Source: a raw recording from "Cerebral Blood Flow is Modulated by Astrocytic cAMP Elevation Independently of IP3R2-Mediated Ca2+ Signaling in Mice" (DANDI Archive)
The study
The authors express bPAC, a bacterial enzyme that makes cAMP under blue light, in mouse cortical astrocytes, and ask whether raised astrocyte cAMP changes vessel diameter and whether this needs calcium release through IP3R2.

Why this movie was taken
It is one of many recordings, from the control group compared with bPAC mice. Male, 12 weeks, awake; somatosensory cortex from above, one-photon macroscope. The metadata names an Itpr2 mutant strain, so this control's IP3R2 genotype is unsure. Albumin-mScarlet labels plasma, so surface vessels are bright. Left: fluorescence. Right: smoothed change from the first 14 s, -5% (black) to +5% (white). Bright lines along both walls mean widening, dark lines narrowing, one of each movement; slow, even brightening of all vessels can come from background bleaching. Blue light is on at 14.2-15.2 s; dimming of all vessels then is light leak. The clip is an excerpt, 0-89.4 s, 150 frames about 0.6 s apart, each averaging 3 raw frames. Sideways shifts were corrected and broad brightness changes divided out, so overall brightness changes cannot be judged. Scale not recorded.

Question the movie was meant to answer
Without the bPAC manipulation, does the blue-light pulse itself alter vessel diameter or brightness, and do vessels change at other times?

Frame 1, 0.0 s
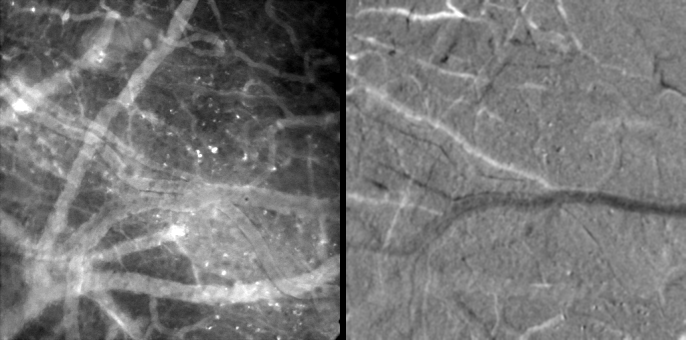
Pial arteries and veins cross the surface of an awake mouse's somatosensory cortex, their plasma labelled with albumin-mScarlet. Arterial smooth muscle sets arterial calibre, responding to neurons, astrocytes, endothelium and arousal, and in awake cortex it also typically oscillates near 0.1 Hz. Veins have little muscle and mostly follow flow and pressure. Astrocyte endfeet wrap penetrating vessels, and the study asks whether cAMP raised there by bPAC alters tone. This control lacks that manipulation, so it tests what the blue pulse at 14.2 s does alone. Its uncertain IP3R2 genotype limits any inference about astrocyte calcium.

The pulse is still ahead, yet the vessels already differ from their 14-s average. A slender branch running diagonally into the central trunk is bright across its whole lumen, not just at its walls, so it probably carries more labelled plasma rather than being wider. The broad trunk it joins is dark across its lumen, which suggests less plasma signal, perhaps from more red cells or a focus change, more than narrowing. Lumen-wide changes in a branch and the trunk it feeds suit merging veins, although flow direction is not yet visible. The vessel running beside the diagonal branch shows only faint, patchy dark edges. Several small vessels are also bright, so the resting network is not static, and later changes must be judged against this drift.

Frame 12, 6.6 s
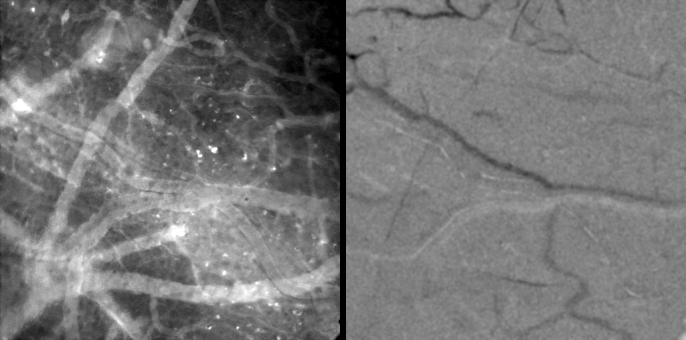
Blood of changing plasma content is streaming through the veins, while arteries separately change calibre, all before the blue pulse. The diagonal vessel's lumen turns from bright to dark between about 2.4 and 5.4 s, and downstream of its junction the trunk now carries a dark stream beside a brighter one. Such side-by-side laminae are typical of merging veins, which supports a venous identity for the diagonal branch. Local red-cell fraction probably sets how much labelled plasma each stream carries. A plasma-bright segment also advances along a winding tributary toward the trunk before darkness follows, which fits transport better than wall movement.

Paired wall lines tell a different story: a curved, probably arterial vessel below the junction has bright edges at 2.4 s and dark edges by 4.2-5.4 s, indicating slight widening, then narrowing. Thin paired lines beside the diagonal vein behave similarly, with a weak bright return at 6.6 s. Smooth-muscle vasomotion or arousal could drive this; a focus shift remains possible.

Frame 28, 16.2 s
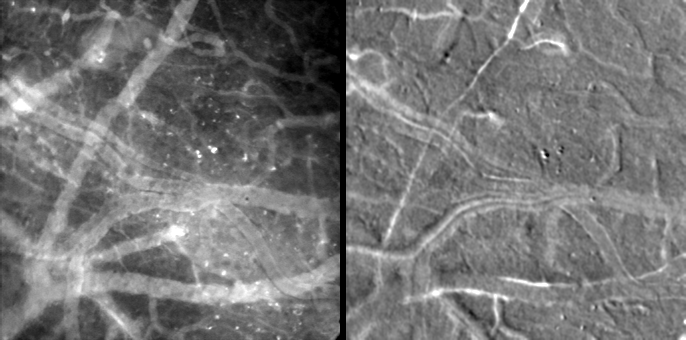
The blue pulse coincides with a sudden brain movement and is followed within about a second by widening of the large lower vessel. Before it, venous blood keeps changing its mix of plasma and red cells: the curved tributary is plasma-poor at 11.4 s, and both streams feeding the trunk are plasma-rich at 13.2 s. The slender artery, followed beside the diagonal vein and along the curved stretch below the junction, briefly widens as paired bright wall lines peak at 8.4 s, then vanish by 9.6 s. Weak vasomotion would fit. It begins widening again at about 13.8 s, just before the light.

A faint tissue shift at 13.2 s has settled by 13.8 s, but a strong relief-like texture appears at 14.4 s, in the first sample with the light on, and outlasts the pulse. The animal probably startles or stirs. During the pulse the diagonal vein and the broad steep vessel dim but the curved stream stays bright, so streaming partly hides the light leak.

At 15.6-16.2 s both walls of the large lower vessel brighten, most clearly away from its branching hub, with no opposing dark wall there. That is widening beyond what displacement explains, and stronger than any swing before the pulse. The steep vessel brightens along one wall only, which could be movement. Startle-linked arousal could relax arterial muscle this fast; blue light can also dilate arterioles directly in naive mice [PMC5290324], and one pulse cannot separate these.

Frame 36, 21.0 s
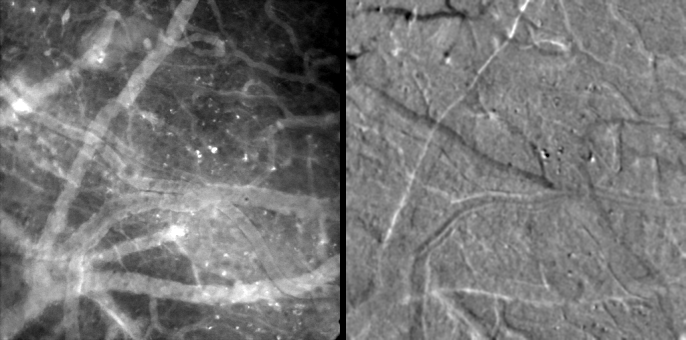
The large lower vessel recovers from its widening after the pulse while the slender artery relaxes and then tightens on its own rhythm. The lower vessel has both walls bright until about 18.0 s; later mainly its far wall stays bright, and the tissue keeps its relief-like texture to 21.0 s, so displacement explains much of that remainder. The clear widening thus lasts roughly 2-3 s, beginning within a second of the light and accompanied by movement. A brief arousal response fits, though a direct light effect on muscle is not excluded.

The artery beside the diagonal vein keeps paired bright wall lines until 18.0 s. They fade by 18.6-19.2 s and give way to thin dark lines at 19.8-20.4 s, weaker by 21.0 s. The curved artery below the junction also loses its bright edges. This widening comes roughly 8-10 s after the previous one and began just before the pulse, so ordinary vasomotion could explain it.

The diagonal vein's plasma-rich stream becomes plasma-poor between 16.8 and 18.0 s, too fast and too lumen-wide for narrowing. Small tributaries carry brief plasma-rich and plasma-poor stretches toward the curved vein, supporting transport of mixed blood.

The broad steep vessel has one bright wall, opposed by a dark one at 18.6-19.2 s, which favours residual displacement over widening.

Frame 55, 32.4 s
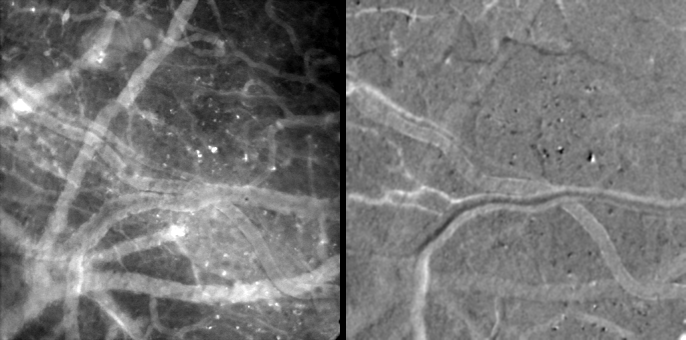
The main artery narrows and widens again while its neighbours do not follow, so muscle tone or pulse pressure is probably acting within this vessel. At 24.6 s, paired dark wall lines run beside the diagonal vein, across the trunk and into the curved artery below the junction, so those two segments are probably one continuous artery. Narrowing fades by 26.4 s; the lower segment is bright at 28.8 s, and bright walls return upstream by about 31.8 s, already weaker at 32.4 s. In awake mice, vasomotion is usually placed between about 0.05 and 0.25 Hz [PMC12361817], so swings lasting several seconds fit smooth-muscle tone. Similar swings before the pulse argue against a specific light effect on this artery.

The trunk vein carries successive tributary contributions: forked branches deliver plasma-rich blood at 22.8 s, the curved vein becomes plasma-rich at 24.6 s, then plasma-poor by 26.4 s. By 30.6-32.4 s, a plasma-poor core flows between richer streams, supporting laminar merging.

The steep vessel's one-sided bright line is gone by 22.8 s, supporting displacement. One-sided lines shift again by 32.4 s, so movement may exaggerate the final arterial widening.

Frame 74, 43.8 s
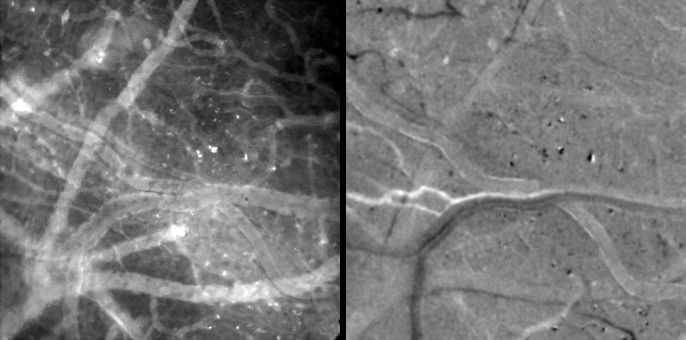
The trunk vein is carrying blood from at least three tributaries side by side, and each keeps changing its plasma share. At 32.4 s the forked branches supply a plasma-rich upper edge, the leftward branch a plasma-poor core and the lower branch a plasma-rich lower edge. The leftward branch is plasma-rich by 34.2 s, the lower one plasma-poor at 36.0 s, and both plasma-poor at 43.8 s, while the forked stream still hugs its wall. Lanes matching their source branches fit laminar venous flow with varying red-cell fraction, not wall movement.

The slender artery completes a full cycle of calibre. Its walls are bright from about 35 s and sharpen together above and below the junction at 37.8-38.4 s; by 40.8-41.4 s paired dark lines show both segments narrowed, and they widen again more weakly by 43-44 s. A cycle of about 6 s fits vasomotion.

The tissue shifts slightly again at 33-36 s, and the large lower vessel brightens along both walls at 34.8-36.6 s, unevenly. The steep vessel's bright line at 36.0 s lies along one wall without a travelling front, so slight movement with some widening is more likely than a plasma stream.

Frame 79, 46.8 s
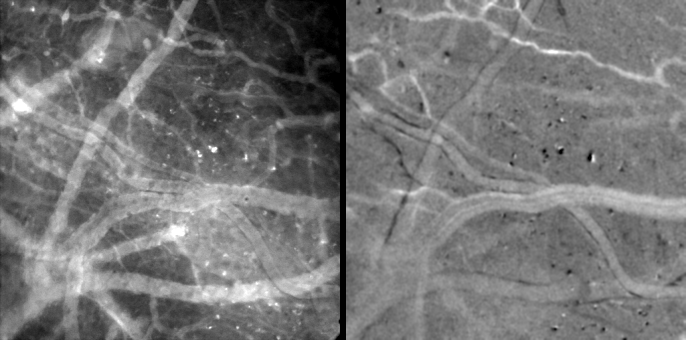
The small pial veins are passing discrete packets of plasma-rich blood downstream, 30 s after the pulse. A slender, branched vessel in the far cortex, plasma-poor at 43.8 s, fills from about 45.0 s. Its bright front moves along it at 45.6 and 46.2 s and reaches the far loop by 46.8 s as its tail fades, so this is transport, not dilation. The trunk vein's lanes again follow their sources: the lower branch turns plasma-rich at 44.4-45.0 s, the diagonal vein briefly at 45.6 s, and the leftward branch at 46.2 s. By 46.8 s nearly the whole trunk is plasma-rich.

The artery goes from slightly wide to slightly narrow: its paired bright walls persist to 45.0 s above and below the trunk, fade at 45.6 s and become paired dark lines by 46.2-46.8 s. Both segments change together over several samples, so a tone or pressure change along one vessel is likely, though aliased heartbeat or a focus shift remains possible.

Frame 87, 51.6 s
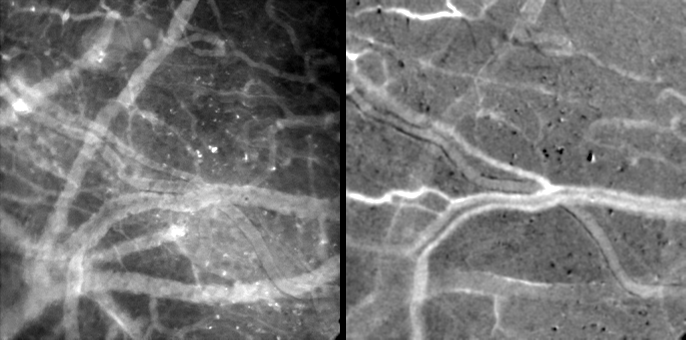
The artery completes another widening and narrowing, and at the end the animal probably stirs as the veins fill with plasma-rich blood. The artery's dark wall lines fade by 47.4-48.6 s, and thin bright lines run along both sides above and below the trunk from 48.6 s, fading by 49.8 s. From 50.4 s both segments narrow together, with paired dark lines clearest at 51.0-51.6 s. The previous wide phase ended near 45 s, making this cycle roughly 5 s, or about 0.2 Hz. That lies within the 0.05-0.25 Hz band used for vasomotion in awake mice [PMC12361817], so muscle tone remains the simplest driver.

Tissue texture sharpens from 50.4 s, indicating brain movement, and by 51.6 s the large lower vessel begins to brighten along both walls, so it starts to widen as the slender artery narrows.

In the trunk's feeders, the lower branch turns plasma-rich by 49.2 s and keeps its stream on the trunk's outer edge, beside a plasma-poor lane. A plasma-rich front then advances down the diagonal vein at 49.8 s and reaches the junction by 51.0 s, when the forked branches also turn rich and supply the opposite edge. A duller core persists between them at 51.6 s. This sequence supports laminar merging, with red-cell fraction probably setting the signal, rather than venous dilation.

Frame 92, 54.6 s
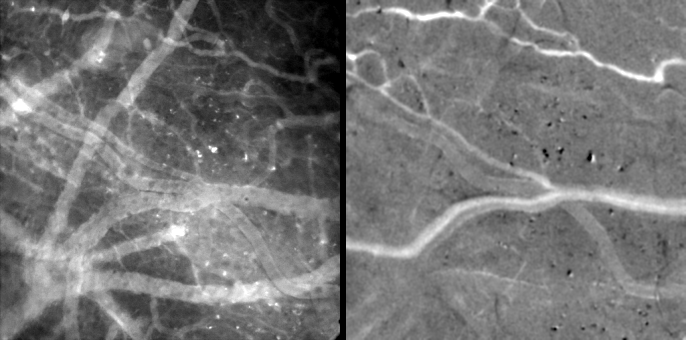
The broad steep vessel and the large lower vessel widen together briefly, just after a movement and long after the pulse, while the slender artery is narrow. Bright lines appear along the steep vessel at 52.2 s, stronger on one wall, then line both walls and outline its side loop by 52.8-53.4 s. The lower vessel's walls, bright since 51.6 s, peak at 52.2-53.4 s. All fade at 54.0 s and are almost gone by 54.6 s. Paired walls along vessels running in different directions argue against simple displacement and favour an arterial identity for both. The tissue was already shifting from 50.4 s, so arousal or a pressure rise tied to stirring is the likeliest driver. The lower vessel widened similarly at 15.6-18.0 s, also with movement, so no light is needed for it.

The slender artery keeps dark wall lines until about 53.4 s and loses them by 54.0 s without clear widening. It therefore behaves oppositely to the steep vessel during this event, so tone or pressure is not changing uniformly across the arteries.

Venous mixing continues, but most veins are now plasma-rich: the thin winding tributary loses its plasma-rich blood by 52.2 s, the leftward branch fills by 52.8 s as the lower one fades, and a plasma-rich front runs along the far vein by 54.0 s.

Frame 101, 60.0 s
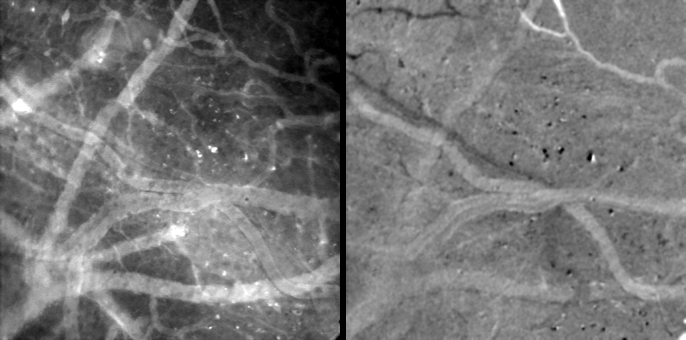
The slender artery widens and largely settles again as a spell of plasma-rich venous blood comes to an end. The artery's lumen is faintly bright without clear edges until 56.4 s. Paired bright wall lines then run along it above and below the trunk from 57.6 to 58.8 s, and they fade by 60.0 s. Three consecutive samples and both segments favour a tone or pressure change over displacement. About 43 s after the pulse, it resembles earlier spontaneous swings.

At 60.0 s the artery, and more weakly the broad steep vessel and the large lower vessel, keep an even lumen glow without wall lines. This could be more plasma signal or background bleaching, so I would not call it dilation.

The trunk and its diagonal and leftward feeders, together with the far vein, have been mostly plasma-rich since about 51-52 s. The trunk nearly loses its signal at 55.8 s, as the lower branch turns plasma-poor, and refills at 56.4 s. The diagonal vein weakens at 58.2 s, is rich again at 58.8 s and is dark across its lumen at 60.0 s, when the far vein's upstream stretch turns plasma-poor and the trunk weakens too. Separate veins changing together suggest something shared upstream of their own tributaries, perhaps flow or pressure, although the forked stem below the trunk does not join in.

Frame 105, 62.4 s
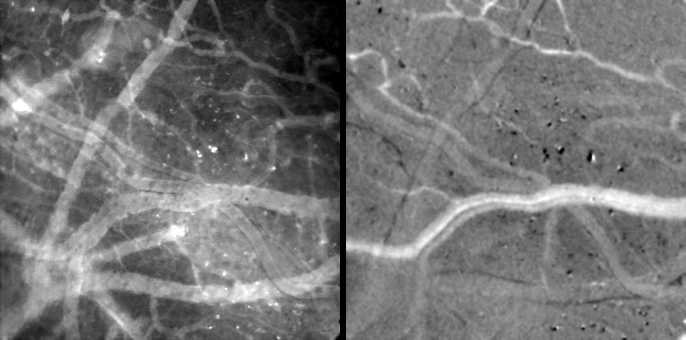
Veins receive a large delivery of plasma-rich blood while the slender artery narrows slightly. The leftward branch brightens from its far end at 60.6-61.2 s; by 61.8 s the bright stream fills the trunk, and by 62.4 s it is strongest there, with a thin, duller lane still following the lower branch. A smaller packet enters a forked vein below the trunk at 61.2 s, climbs toward it by 61.8 s and leaves the fork empty behind it by 62.4 s. The far vein's upstream stretch goes from plasma-poor to plasma-rich by 61.8 s, then its front runs downstream. Moving fronts fit transport, with low red-cell fraction probably giving the signal, not dilation.

The slender artery's walls weaken at 61.8 s and reach a low at 62.4 s in segments above and below the trunk, darkest on one side above it, so it has probably narrowed slightly from its width near 60 s. The large lower vessel has one bright and one dark wall at 60.6 s and the reverse at 61.8-62.4 s, and the steep vessel darkens along one wall only. Both patterns favour displacement over narrowing. All this comes about 47 s after the pulse.

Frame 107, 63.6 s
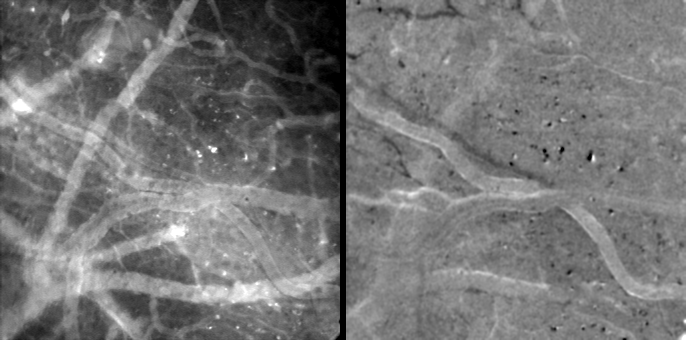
The slender artery widens while the large venous delivery washes out. Its lumen brightens along its length above and below the trunk at 63.0 s. By 63.6 s bright wall lines border much of both segments, stronger on one side. Both segments rise together with no travelling front, so a tone or pressure change probably acts along the vessel. The even glow may add a higher plasma fraction, and slight displacement could explain the uneven edges. About 48 s after the pulse, this resembles earlier spontaneous swings.

The leftward branch loses its plasma-rich blood by 63.0 s, the trunk keeps a weaker stream, and by 63.6 s the trunk is near baseline while a small side tributary still feeds it. The diagonal vein's lane and the far vein's upstream stretch turn plasma-poor, and the far vein's packet drains downstream.

The steep vessel's dark edge disappears by 63.6 s, and the large lower vessel flips to one bright wall. Single-wall changes that reverse within a second or so fit displacement better than a change in width.

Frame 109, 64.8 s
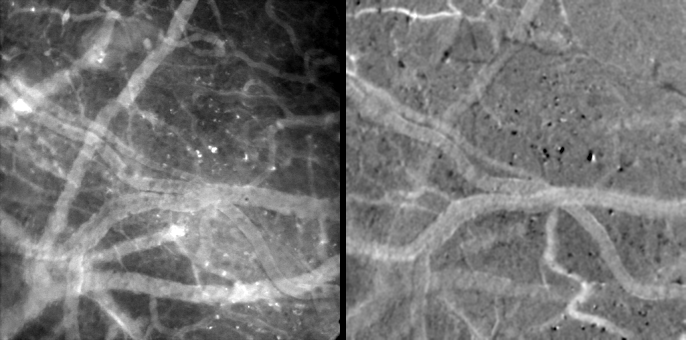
Plasma-rich blood floods the veins again while the artery's widening ends. At 64.2 s the leftward branch carries fine parallel lanes, the strongest fed by the small side tributary; by 64.8 s plasma-rich blood fills nearly its whole width and the trunk beyond. The forked vein below fills first in its distal arms at 64.2 s, then up its winding stem to the trunk at 64.8 s, so its packet moves by transport. The diagonal vein's lane goes from plasma-poor to rich, and the far vein's upstream stretch refills while its downstream end is still poor. The leftward, forked and far veins also filled together about 3 s earlier, so a shared driver, perhaps breathing or a flow pulse, may act alongside local red-cell mixing.

The slender artery keeps its bright walls until 64.2 s, then only a lumen glow remains. The steep and large lower vessels glow similarly, and the latter loses its one-sided line. As at 60.0 s, this is more plausibly plasma signal than dilation.

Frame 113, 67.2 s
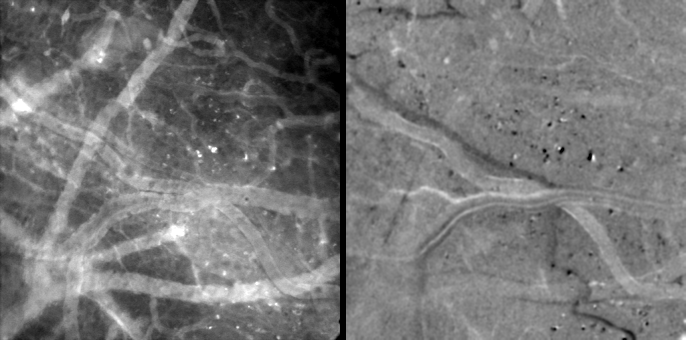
The veins flush out their plasma-rich delivery and refill from separate sources, while the slender artery stays slightly bright. In the forked vein below the trunk, the packet's tail is all that remains in the stem at 65.4 s, as its stream runs along the trunk's near edge; by 66.0 s the stem is plasma-poor. The far vein's packet likewise runs past a plasma-poor stretch and reaches the distal loop by 66.6 s, with plasma-poor blood behind it. The lower branch turns dark by 66.0 s. By 67.2 s the trunk holds a thin plasma-rich lane between poorer ones, and the small side tributary feeds a rich stream on the opposite side. The diagonal vein becomes plasma-poor from 66.6 s. Lanes this narrow need laminar flow with little mixing, and fit varying red-cell fraction.

The artery keeps its lumen glow, and edges sharpen on both walls upstream at 67.2 s, perhaps the start of another widening. The large lower vessel's dark and bright walls at 66.6 s fade by 67.2 s, suggesting displacement.

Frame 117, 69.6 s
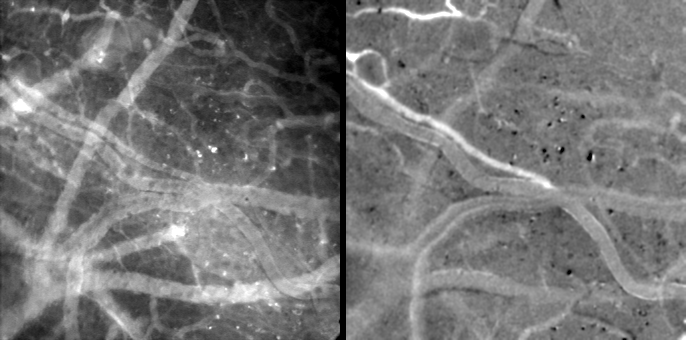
Plasma-rich blood sweeps down the diagonal vein as the slender artery completes another widening. The vein is plasma-poor until 67.8 s. At 68.4 s only its downstream half stays dark, at 69.0 s its upstream part is bright, and by 69.6 s the stream reaches the trunk junction, with the small upstream loop also filled. This moving front means transport, with low red-cell fraction the probable cause.

The far vein's upstream stretch also goes from plasma-poor to plasma-rich at 69.0-69.6 s, the lower branch switches likewise by 69.6 s, and the forked vein's stem loses its darkness. Near-simultaneous refilling recurs about 5 s after the last, supporting a shared driver. Breathing, which I suggested, is normally much faster in awake mice, so it would fit only if undersampled.

The artery holds paired bright walls above and below the trunk from 67.8 to 69.0 s, then mainly glows at 69.6 s, resembling its earlier swings. The large lower vessel's bright and dark walls at 68.4-69.0 s again suggest displacement, and the steep vessel glows without clear widening.

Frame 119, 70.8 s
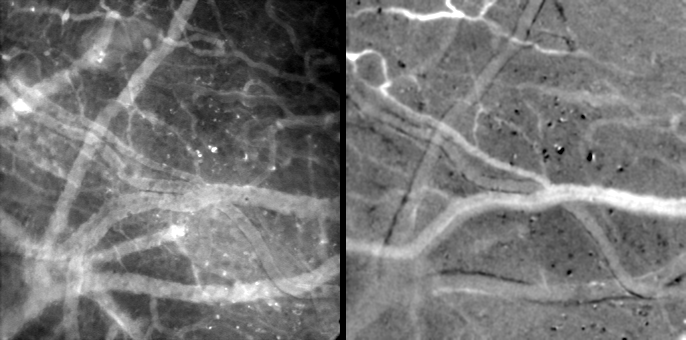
Plasma-rich blood from two tributaries floods the trunk vein, while the artery swings from wide to narrow. The leftward and lower branches both fill between 69.6 and 70.2 s, and the trunk brightens to well past the junction within that one sample. By 70.8 s the lower branch has washed out, but the leftward branch still feeds the trunk. The diagonal vein's packet is also thinning, although its small upstream loop stays rich. In the far vein, the rich front moves out of the upstream stretch and travels well downstream by 70.8 s. This refill comes about 5-6 s after the last large one, again suggesting a shared driver upstream of separate tributaries.

The slender artery's walls darken weakly on both sides by 70.2 s. By 70.8 s thin dark lines border its upper segment, with a dark edge below the junction, so it narrows within about 1-2 s of the wide phase that ended near 69 s. This comes as the veins refill, so the two may share a cause. One dark edge also appears along part of the steep vessel. The large lower vessel reverses its bright and dark walls, so brain movement probably contributes.

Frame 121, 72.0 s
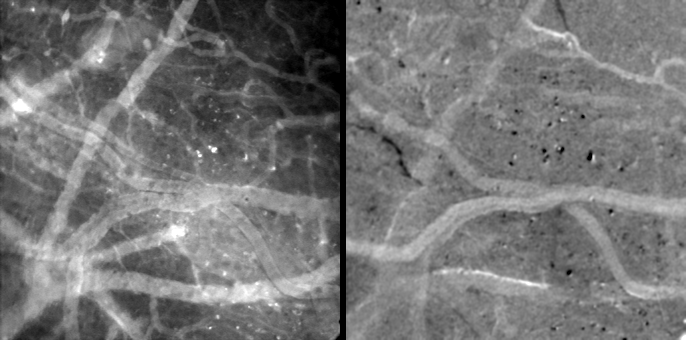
The veins wash out their plasma-rich delivery while the slender artery's slight narrowing ends. The diagonal vein's rich lane weakens by 71.4 s and is gone by 72.0 s, as its small upstream loop drains. The trunk loses its strong signal and keeps only an even residue from the leftward branch. In the far vein, the packet reaches the distal loop at 71.4 s, and by 72.0 s only its tail is bright near the upstream fork. The thin winding tributary turns plasma-poor, and its dark stretch lengthens slightly downstream by 72.0 s. These staggered changes again fit transport of blood with varying red-cell fraction.

The artery's dark wall lines have largely gone by 71.4 s, leaving a uniform lumen glow that does not establish dilation. The steep vessel's dark edges vanish too, so both probably recovered from a brief shared tone or pressure change, or from a shift. The large lower vessel's near wall flips from dark to bright without a matching opposite wall, favouring displacement.

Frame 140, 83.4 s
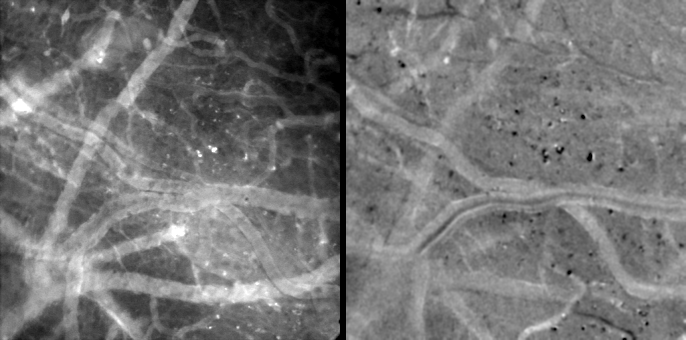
The slender artery widens once strongly and settles, while a plasma-poor core in the trunk vein is repeatedly flooded by plasma-rich blood. After a weaker swing near 75-76 s, bright lines border both artery walls above the junction at 79.8 s and, less evenly, the segment below; they thin by 81.6 s and leave only a lumen glow at 83.4 s. The large lower vessel shows a one-sided bright wall at 79.8 s, so movement probably contributes. Yet it did the same at 72.0 s without paired artery lines, so displacement alone is unlikely. About 65 s after the pulse, this fits another spontaneous tone or pressure swing.

From the fork of the leftward and lower branches, a narrow plasma-poor lane runs between richer ones near 75.6, 78.0, 80.4 and 82.8-83.4 s, and plasma-rich blood replaces it at 76.2, 79.2 and 81.6 s. The lane therefore returns every 2.4-3 s rather than persisting, while the trunk's width hardly changes. That supports laminar merging of streams that probably differ in red-cell fraction, with a regular change in supply. The diagonal vein and the far vein's upstream stretch turn plasma-rich together at 73.2, 76.2 and 78.6 s and drain between, which suggests a shared rhythm, perhaps in flow or an undersampled faster cycle.

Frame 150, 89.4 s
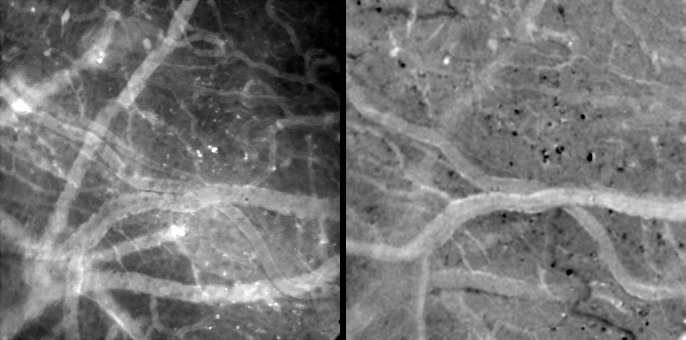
Plasma-poor blood keeps returning to the leftward branch until plasma-rich blood again replaces it across the trunk, while the slender artery makes one more brief widening. Plasma-rich blood floods the lane at 84.0 s; the plasma-poor lane is back by 85.2-85.8 s, is flooded again at 87.0 s and sharpens at 88.2 s, keeping the rhythm of roughly 2.4-3 s. Meanwhile, the lower branch delivers a rich packet at 86.4-87.0 s, and the small side tributary strengthens the opposite edge at 87.6-88.2 s. By 89.4 s the leftward branch and trunk are rich across nearly their full width, so changing supply, probably of red cells, explains the filling better than dilation.

The artery shows bright edges above the junction at 86.4 s, with an uneven edge below. The dark band beside it at 87.6 s is the diagonal vein carrying plasma-poor blood, not a displaced arterial wall. The large lower vessel's opposed bright and dark walls at 89.4 s suggest displacement.

Similar slender-artery and venous swings occurred before the pulse, so neither shows a distinct light response. The brief widening of the large lower vessel at 15.6-18.0 s is the one calibre change tied to the pulse, and it recurred at 51.6-54.0 s without light, so stirring or arousal could explain both. No sustained response is seen, though one trial cannot exclude a small one.

